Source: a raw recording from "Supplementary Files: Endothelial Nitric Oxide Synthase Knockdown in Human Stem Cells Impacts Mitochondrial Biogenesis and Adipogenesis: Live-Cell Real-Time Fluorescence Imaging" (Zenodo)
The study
The authors put an inducible lentiviral eNOS knockdown vector into human adipose-derived mesenchymal stem cells and follow mitochondria and fat-cell differentiation in adipogenic medium (insulin, IBMX, dexamethasone). Knockdown cells were cultured with dye-stained control cells or with mitochondria purified from control cells.

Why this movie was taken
It is one of three supplementary time-lapses, labelled as knockdown cells with cell-free mitochondria. The label is uncertain: whole red-stained cells with little or no GFP are present at the start, so control or pre-stained cells may be included. Green: TurboGFP reporter of the knockdown vector. Red: MitoTracker Red CMXRos (mitochondria). Blue: Hoechst 33342 (DNA). Red over green looks yellow; blue over green looks cyan. There is no lipid stain. Single field, live cells on glass, 37 C, 5% CO2, inverted fluorescence microscope. 379 frames, labelled days 13 to 24, but with no time stamps; frame interval, scale and time of mitochondria addition are unknown. Made from an 8-bit merged AVI with the brightest green saturated, shrunk, gamma 0.7, so intensities are not quantitative. Video 2 carries the preceding day range but appears to show a different field.

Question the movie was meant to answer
How do the cells, their GFP reporter signal and the red-labelled mitochondria behave over time in this culture, and does any red material pass into green cells?

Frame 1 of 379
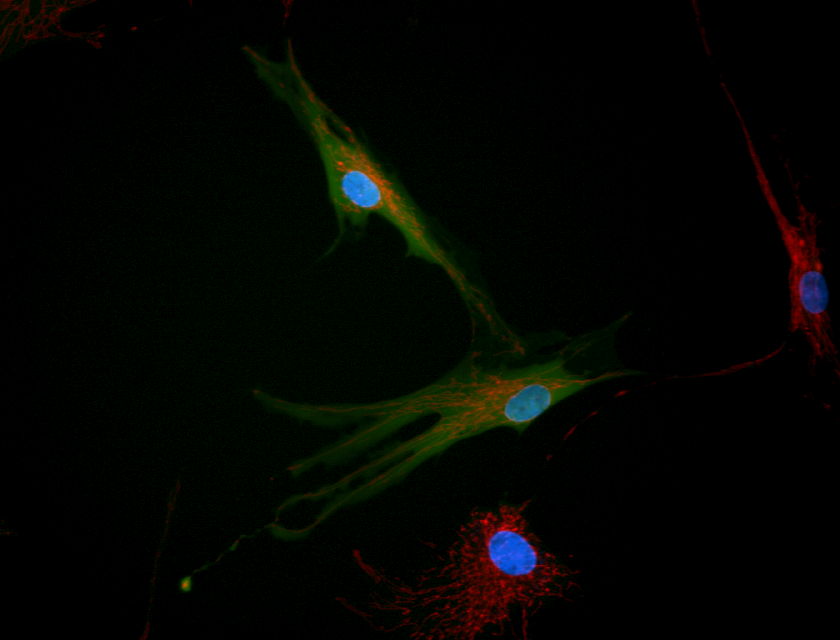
These human mesenchymal stem cells are being pushed toward the fat lineage while an inducible vector lowers eNOS. In other cells, nitric oxide from eNOS tunes respiration and supports mitochondrial biogenesis, which adipogenesis needs, so the experiment asks whether knockdown cells can take up healthy mitochondria. TurboGFP reports vector expression, Hoechst marks the nuclei, and MitoTracker enters mitochondria according to their membrane potential and is then largely retained.

At the start, two spread, spindle-like cells express TurboGFP through the cytoplasm; their neighbours show little or none and carry stronger MitoTracker signal. These are probably control or pre-stained cells, although weak vector expression could look the same. All still look fibroblastic, with no rounded, droplet-filled adipocyte shape.

The GFP cells already hold MitoTracker-labelled mitochondria, drawn into long threads around the nucleus and out along the processes, probably on microtubules. Labelled mitochondria inside a GFP cell therefore cannot by themselves show transfer: they may be the cell's own, stained directly or by leaked dye, or acquired earlier. The lower GFP cell also trails a thin, beaded strand ending in a bulb with both signals, probably a retraction fibre. Convincing uptake would require following labelled material from outside into a GFP cell.

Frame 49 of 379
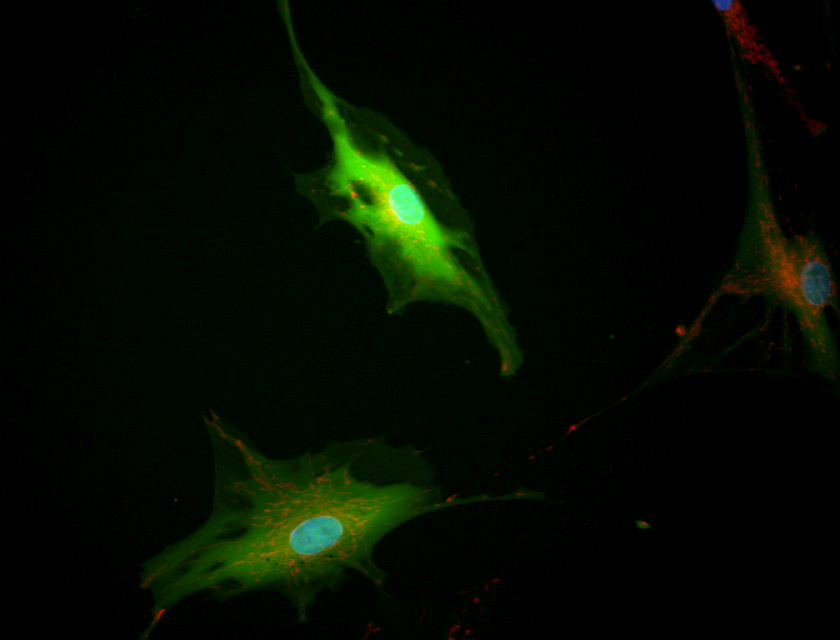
The knockdown vector is becoming more active: TurboGFP accumulates steadily in the upper cell's cytoplasm and nucleus, probably because a stable reporter is made faster than it is lost. The strongly MitoTracker-stained cell to the right also gradually gains TurboGFP, so my reading of it as a control is doubtful; it is more likely a vector-carrying cell that was expressing weakly. Its labelled mitochondria spread out as it flattens, without a clear fall in MitoTracker signal around the nucleus.

The two GFP cells, whose edges overlapped at the start, separate. The lower one withdraws its long processes and spreads with broad lamellae, and its mitochondria shift from parallel threads to shorter pieces radiating around the nucleus, probably following the rearranged microtubules. The red-only neighbour crawls away. The right-hand cell's beaded, mitochondria-bearing thread touches the tip of the lower cell early on, lets go, and later reaches close to that cell's tail: a possible contact route, but no labelled mitochondrion is seen crossing. A compact MitoTracker-bright particle also moves from beside the right-hand cell's nucleus to its edge and rides out along the process. Neither cell has rounded into an adipocyte.

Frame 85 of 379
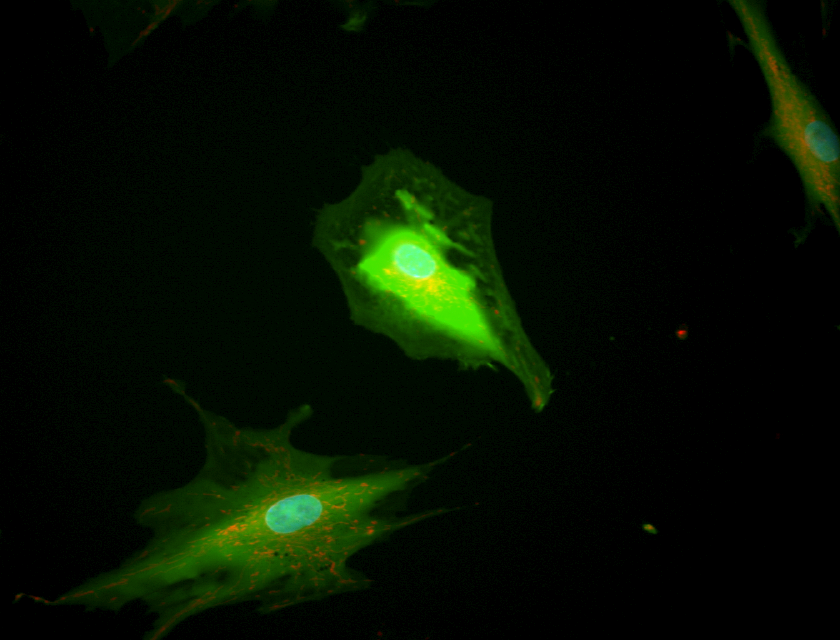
The upper GFP cell rebuilds its shape: it withdraws its long upper process while spreading a broad, thin lamella, and its thicker cytoplasm gathers around the nucleus. Mitochondria collect there too, leaving few in the lamella, probably through actomyosin contraction and microtubule-based transport. Thickening can raise the TurboGFP signal without new expression. This is not adipocyte rounding, since the cell stays flat-edged and tailed.

As that process withdraws, a thin strand carrying labelled specks briefly trails from the cell, then is lost; no speck is followed inside. The right-hand cell pulls in its branched, beaded process, closing the possible contact route without visible transfer, and becomes a slim spindle. In retracting it leaves its compact MitoTracker-bright particle behind on the glass. The cell has shed labelled material of its own, so free particles in this culture need not be added mitochondria. Its stronger TurboGFP fits continued expression, partly helped by compaction. A MitoTracker-bright cell without detectable GFP passes close beside it and leaves.

The lower cell retracts its tail but extends the opposite side. Its mitochondria become more mixed, with threads and dots, possibly from fission or focus.

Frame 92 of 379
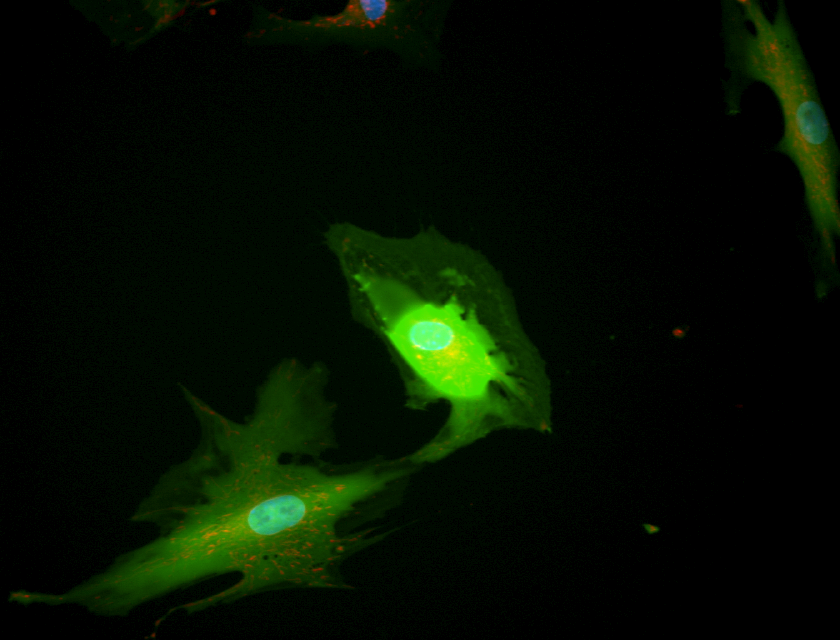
The upper GFP cell now migrates toward its lower neighbour and makes contact. A small ruffling protrusion on its near side, probably driven by actin assembly, grows into an arm that meets the lower cell's thin process and then widens into a broad bridge. The nucleus and surrounding thick cytoplasm follow, while the thin rear lamella is drawn along behind.

A few MitoTracker specks already lie along the lower cell's process before contact, and one sits near the meeting point, but none can be followed across. The lower cell's TurboGFP does not jump, so the images give no sign of open cytoplasmic exchange; touching or overlapping edges explain the bridge. Both partners express the reporter, so transfer here would not demonstrate rescue by control mitochondria anyway.

The lower cell pushes a fan-shaped lamella toward its neighbour, nearly free of labelled mitochondria. A strongly MitoTracker-labelled cell with faint TurboGFP enters at the upper margin, without touching the pair. The right-hand cell keeps its slim, migratory shape, and no cell rounds up like an adipocyte.

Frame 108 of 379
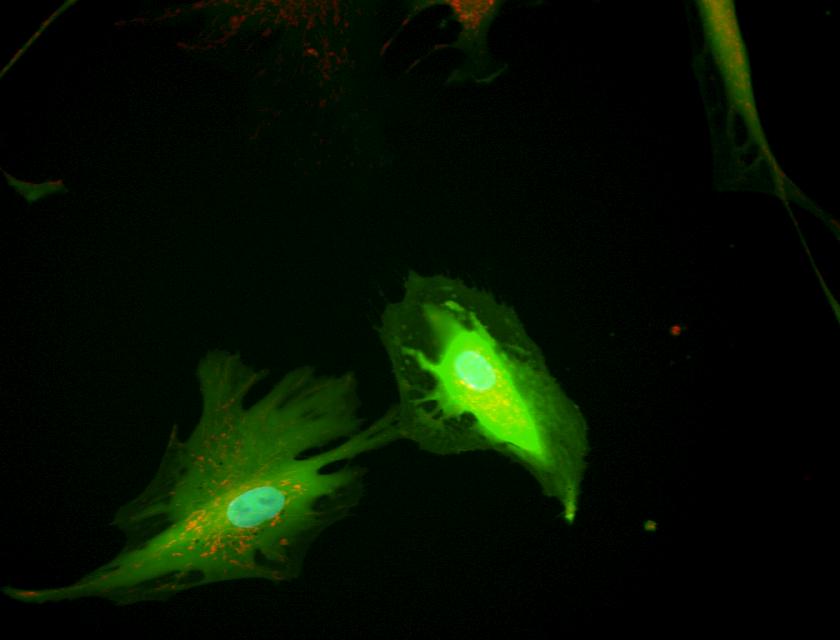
The upper GFP cell breaks off its advance and turns away from its neighbour, resembling the contact inhibition of locomotion known in other fibroblast-like cells. Its broad arm quickly narrows and is absorbed into a new lamella, while a ruffling tip forms on the far side and the thick cell body lengthens toward it, probably because actin assembly and contraction have been repolarised. The lower cell keeps or renews the contact: its edge thins and splits into strands reaching the upper cell's margin, probably stretched as the cells pull apart.

This reversal supports adhesion or overlap rather than fusion. The strands carry few MitoTracker specks, none of which can be followed across. The lower cell's labelled mitochondria now enter its formerly almost empty fan, consistent with transport outward after the lamella forms.

The right-hand cell migrates out, drawing a long tail. A MitoTracker-rich cell with little TurboGFP spreads in from above but touches neither partner. No adipocyte rounding appears.

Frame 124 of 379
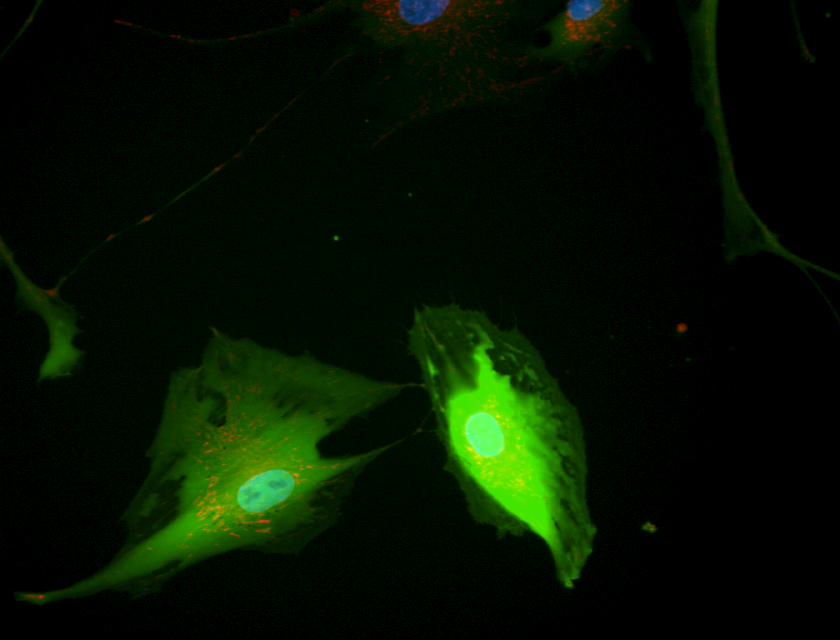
A possible route for mitochondrial transfer now appears. A TurboGFP-bearing process at the left margin reaches toward the MitoTracker-rich upper cell, meets its edge or a fine extension, then withdraws. A long, thin strand stays stretched between them, with MitoTracker beads along it and a labelled patch where it joins the process. In other cells, tunnelling nanotubes can form this way, when touching cells separate, and can carry mitochondria. This strand could equally be a closed tether or retraction fibre. The process already had labelled material near its tip before contact, and no bead can be followed into it, so transfer is not shown. The upper cell's Hoechst-stained nucleus has little TurboGFP, so it could be a control donor or a weak expresser.

The GFP pair keeps pulling apart. The lower cell's strands merge into one process, labelled mitochondria enter its base, and it then thins to a thread while the fan makes a second contact. Continued cytoplasmic separation again argues against fusion. Neither cell rounds up.

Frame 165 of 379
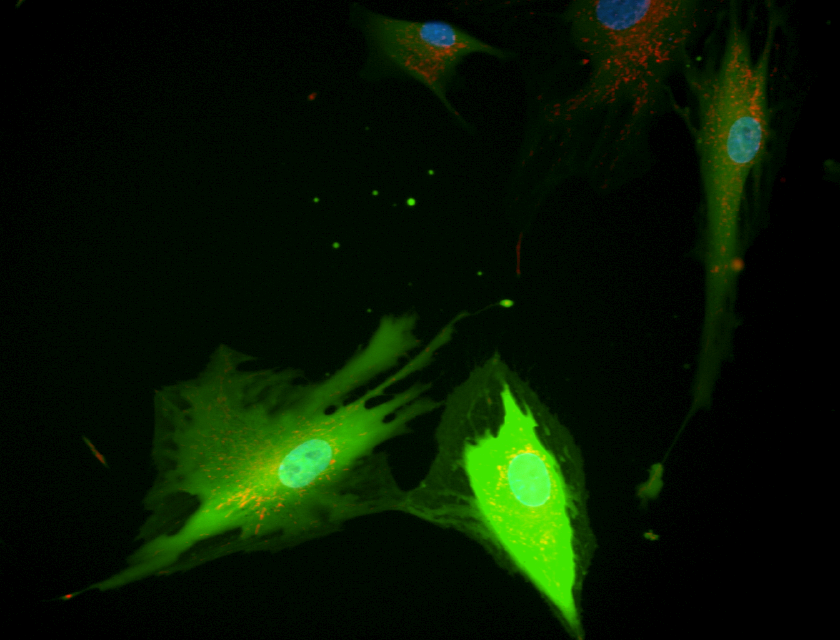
The strand suspected of transferring mitochondria soon breaks, so it probably was a stretched tether or retraction fibre. The MitoTracker-rich cell leaves labelled fibre behind as it moves away; the left-hand process then extends a beaded tip to the lower cell's edge and retracts, shedding a fragment with both signals. None is seen entering a cell.

The right-hand cell now retrieves its own shed particle. It returns along the process it had kept in view and reaches the MitoTracker-bright particle it left on the glass. A fine filament links the two, the particle is reeled to the process within about five frames, and it is then carried toward the cell body over roughly the next dozen. Virus particles move this way on filopodia and retraction fibres, bound outside the membrane and dragged by actin retrograde flow (PMC2518865). Here the particle may be on the surface or inside. Because this cell shed it, its capture is recovery rather than transfer from a control cell. A larger round body with both signals nearby was already on or in this cell and is not the particle.

The lower cell's arm slides past its neighbour and splits into fingers, one ending in a TurboGFP-filled bulb. The pair briefly parts, then the upper GFP cell sends out a thin lamella that renews contact. Their TurboGFP levels still differ, and neither cell rounds up.

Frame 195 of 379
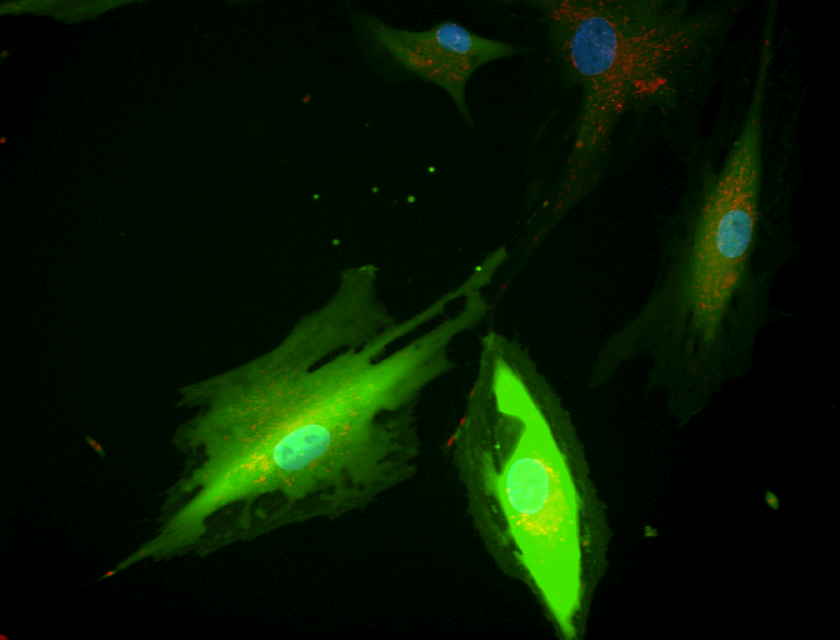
The MitoTracker-rich cell brings mitochondria, or a mitochondria-like remnant, right up to the brighter GFP cell (the former upper one). A labelled segment on its fine fibre drifts down, curls, lies along that cell's lamella, then condenses into a clump. The clump stays at the outer edge, so the movie shows delivery or adhesion, not uptake. The donor meanwhile extends a thicker process, which its mitochondria enter, probably along microtubules. Faint TurboGFP there suggests weak vector expression, making it a doubtful control donor.

The GFP pair's bridge thins to a thread and parts, while the other partner merges its fingers into an arm, absorbing the bulb-tipped strand, and reaches toward the donor's process without visible transfer.

The right-hand cell advances, replaces its retracting tail with a broad lamella, and apparently engulfs its recovered particle. The particle first lies at the thin margin beside the thick cytoplasm, then in or over a round TurboGFP-poor pocket. The pocket tightens within about three frames, and the particle moves on with the cell, embedded among its mitochondria. Macropinocytosis or phagocytosis would look like this, though a surface fold cannot be excluded, and the material is the cell's own. The larger round body lags behind the advancing nucleus and is a separate object. No cell rounds up.

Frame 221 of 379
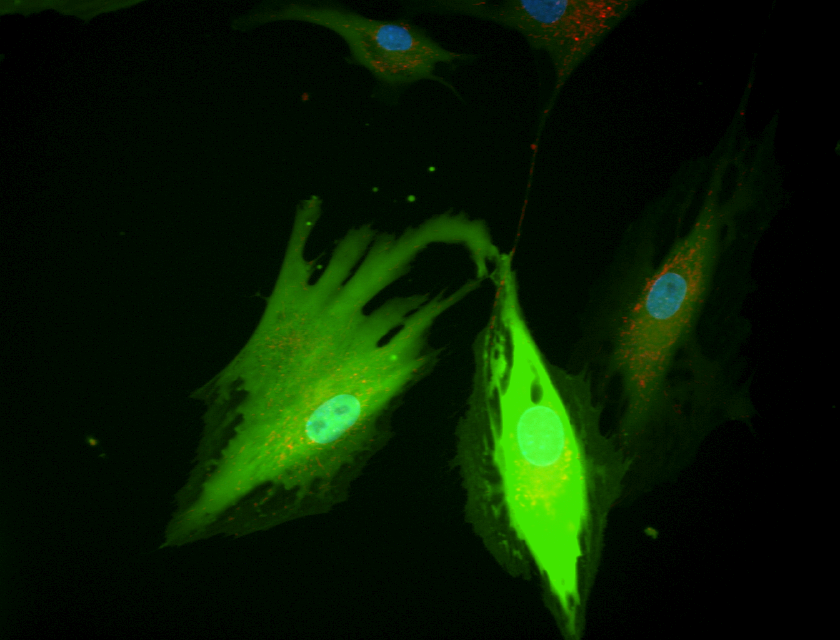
The lower GFP cell now shows that it can draw outside-lying material inward. A TurboGFP speck that had lain on the glass before the arm covered it moves quickly rearward from the arm tip, then stalls beside the nucleus. Actin-driven flow on the surface or internalisation followed by dynein transport could do this. The speck was already there when the neighbouring strand formed its bulb, so it is shed debris rather than a remnant of that bulb; it carries no clear MitoTracker signal. The cell then redirects a broad lamella over other TurboGFP debris and splits it into fingers, one curving to the brighter cell's tip.

The MitoTracker-rich donor crawls away, and its process thins to a beaded thread reaching that same tip, which has grown toward it. No bead can be followed in. The delivered clump stays at the brighter cell's edge for most of this interval, then is drawn out along the margin into a streak nearer the tip, in line with the thread, which probably pulls it.

The brighter cell's thick cytoplasm closes around a cleft, leaving a TurboGFP-poor pocket, so this is unlikely to be a lipid droplet. The right-hand cell migrates in until its lamella meets this cell's edge.

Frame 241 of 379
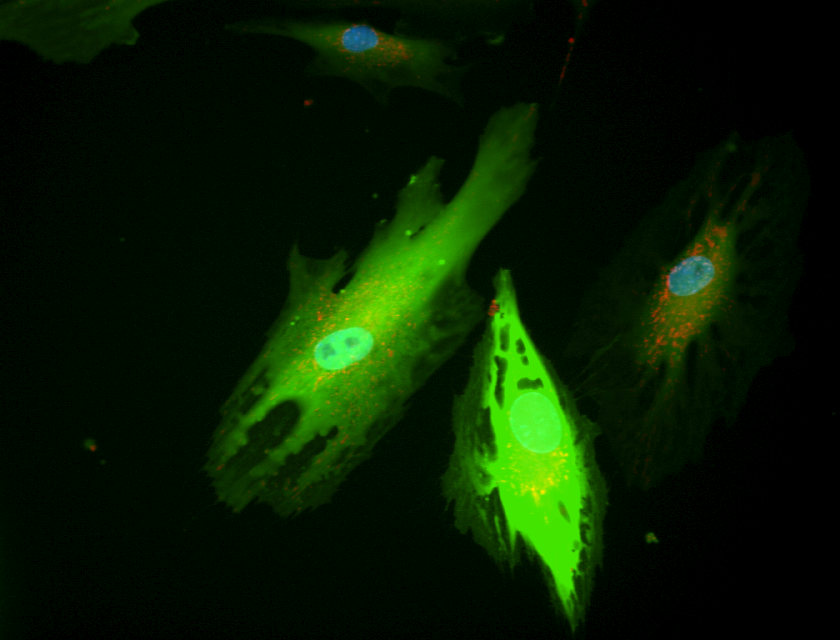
The lower GFP cell gives up its curved finger and migrates along a new axis. A bulb sprouts from that finger and grows rapidly past the brighter cell's tip as the old contact lets go; the neighbouring fingers then merge into one broad arm. The nucleus follows more slowly, and labelled mitochondria fill the arm's base but hardly its tip, as expected if actin-driven protrusion leads and microtubule transport follows. Late on, a smaller finger reaches TurboGFP debris, which then sits on its tip, suggesting capture.

The donor leaves and its thread breaks, the upper part staying on the donor's side. The streak at the brighter cell's tip then condenses into a compact clump, so it was probably a remnant held stretched by the thread. It still lies at the outer edge: deposited, not shown to be internalised.

The brighter cell's TurboGFP-poor pockets multiply and change shape quickly, resembling thin cytoplasm or vacuoles more than lipid droplets. The right-hand cell withdraws, leaving fine retraction fibres, and spreads into a broad lamella.

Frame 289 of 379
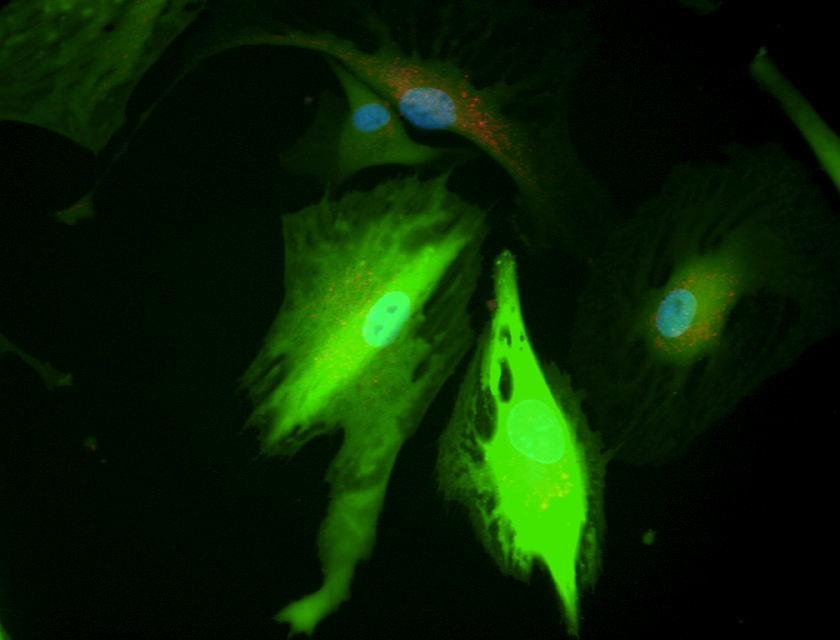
The lower GFP cell gives up its new axis almost at once. Its broad arm shrinks to a spike while a lamella fans out beside it and absorbs it. A small protrusion then grows from the opposite edge into a long arm with a spreading foot. The arm extends beyond the cell's earlier outline, so it is actively growing rather than a tail left behind. The thick cytoplasm condenses into a ridge and the nucleus aligns with it, probably through actomyosin tension. Labelled mitochondria stay around the nucleus and hardly enter the new arm.

The clump on the brighter cell stays almost still at the outer edge as that cell's tip extends past it, which favours a stuck remnant over uptake. Its MitoTracker signal rises and falls between neighbouring frames, as focus changes would make it, so no steady dye loss can be read from it.

A MitoTracker-rich cell, perhaps the returning donor, presses against the weak TurboGFP cell above. That neighbour's own MitoTracker signal becomes harder to see, so contact brings no visible gain. The right-hand cell gathers its mitochondria on one side of its nucleus and its lamella touches the brighter cell again. No cell rounds up.

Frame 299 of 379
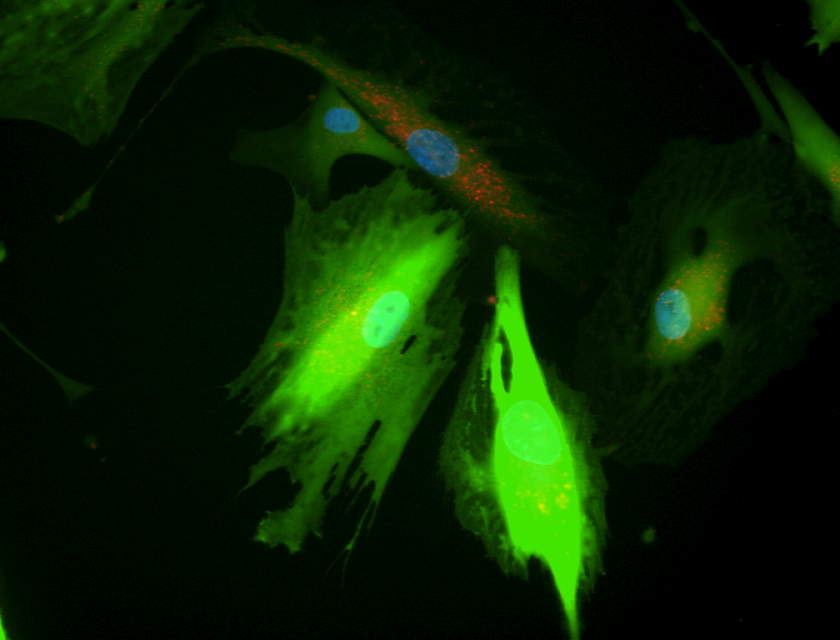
The lower GFP cell tries one protrusion, then replaces it. Its long arm first grows out of the field, then narrows and pulls back toward the cell body, ending as short fingers with fine retraction fibres. As the arm retreats, a neighbouring finger lengthens and spreads into a ruffled foot, probably because actin assembly shifts there while the arm's adhesions fail. The nucleus barely moves and labelled mitochondria stay near it, so this is edge remodelling without net migration.

The clump beside the brighter cell stays in the same place outside it and keeps its label; it still shows no uptake. That cell's pockets merge into a slit, and the right-hand cell opens rounded gaps in its thick cytoplasm, probably thinned regions.

The MitoTracker-rich cell moves toward the GFP pair with mitochondria ranged along both sides of its nucleus. Its weak TurboGFP neighbour shifts away, spreading a process outward, and gains no obvious MitoTracker signal. No cell rounds up.

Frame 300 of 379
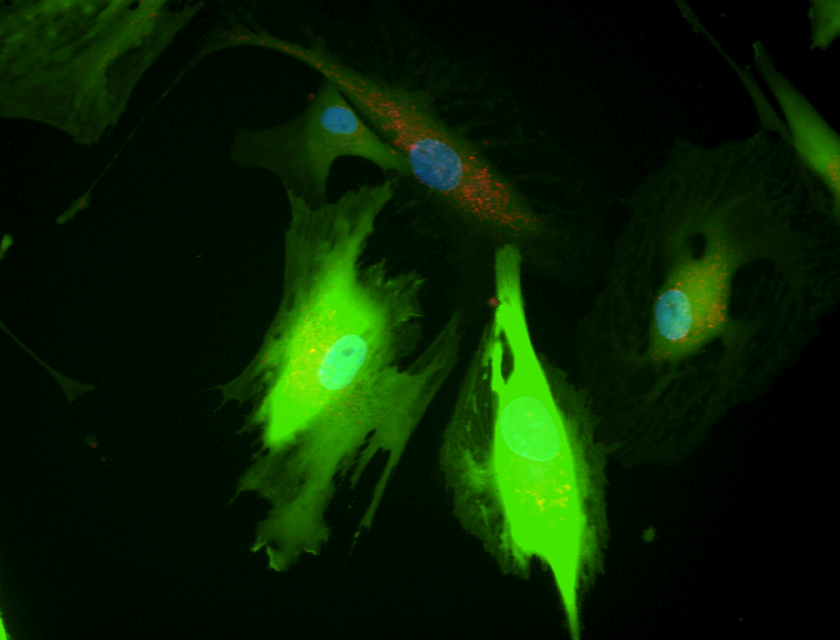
The lower GFP cell abruptly recoils from the side facing the MitoTracker-rich and brighter cells, turning its edge remodelling into real movement of the cell body. Its nucleus shifts about one nuclear length away, while its neighbours hardly move. The former broad edge collapses into a deep notch between a narrow upper arm and a spike toward the brighter cell, probably because adhesions between those anchored points failed under actomyosin tension. Contact with the MitoTracker-rich neighbour may have triggered this, but spontaneous detachment would look the same. A small ruffle lines the notch and the opposite foot extends slightly, so protrusion continues.

Thick cytoplasm now surrounds labelled mitochondria that lay in thinner cytoplasm beside the nucleus. Their stronger overlap with TurboGFP therefore reflects compaction, not uptake. The clump stays outside the brighter cell, and no labelled material is seen crossing between cells.

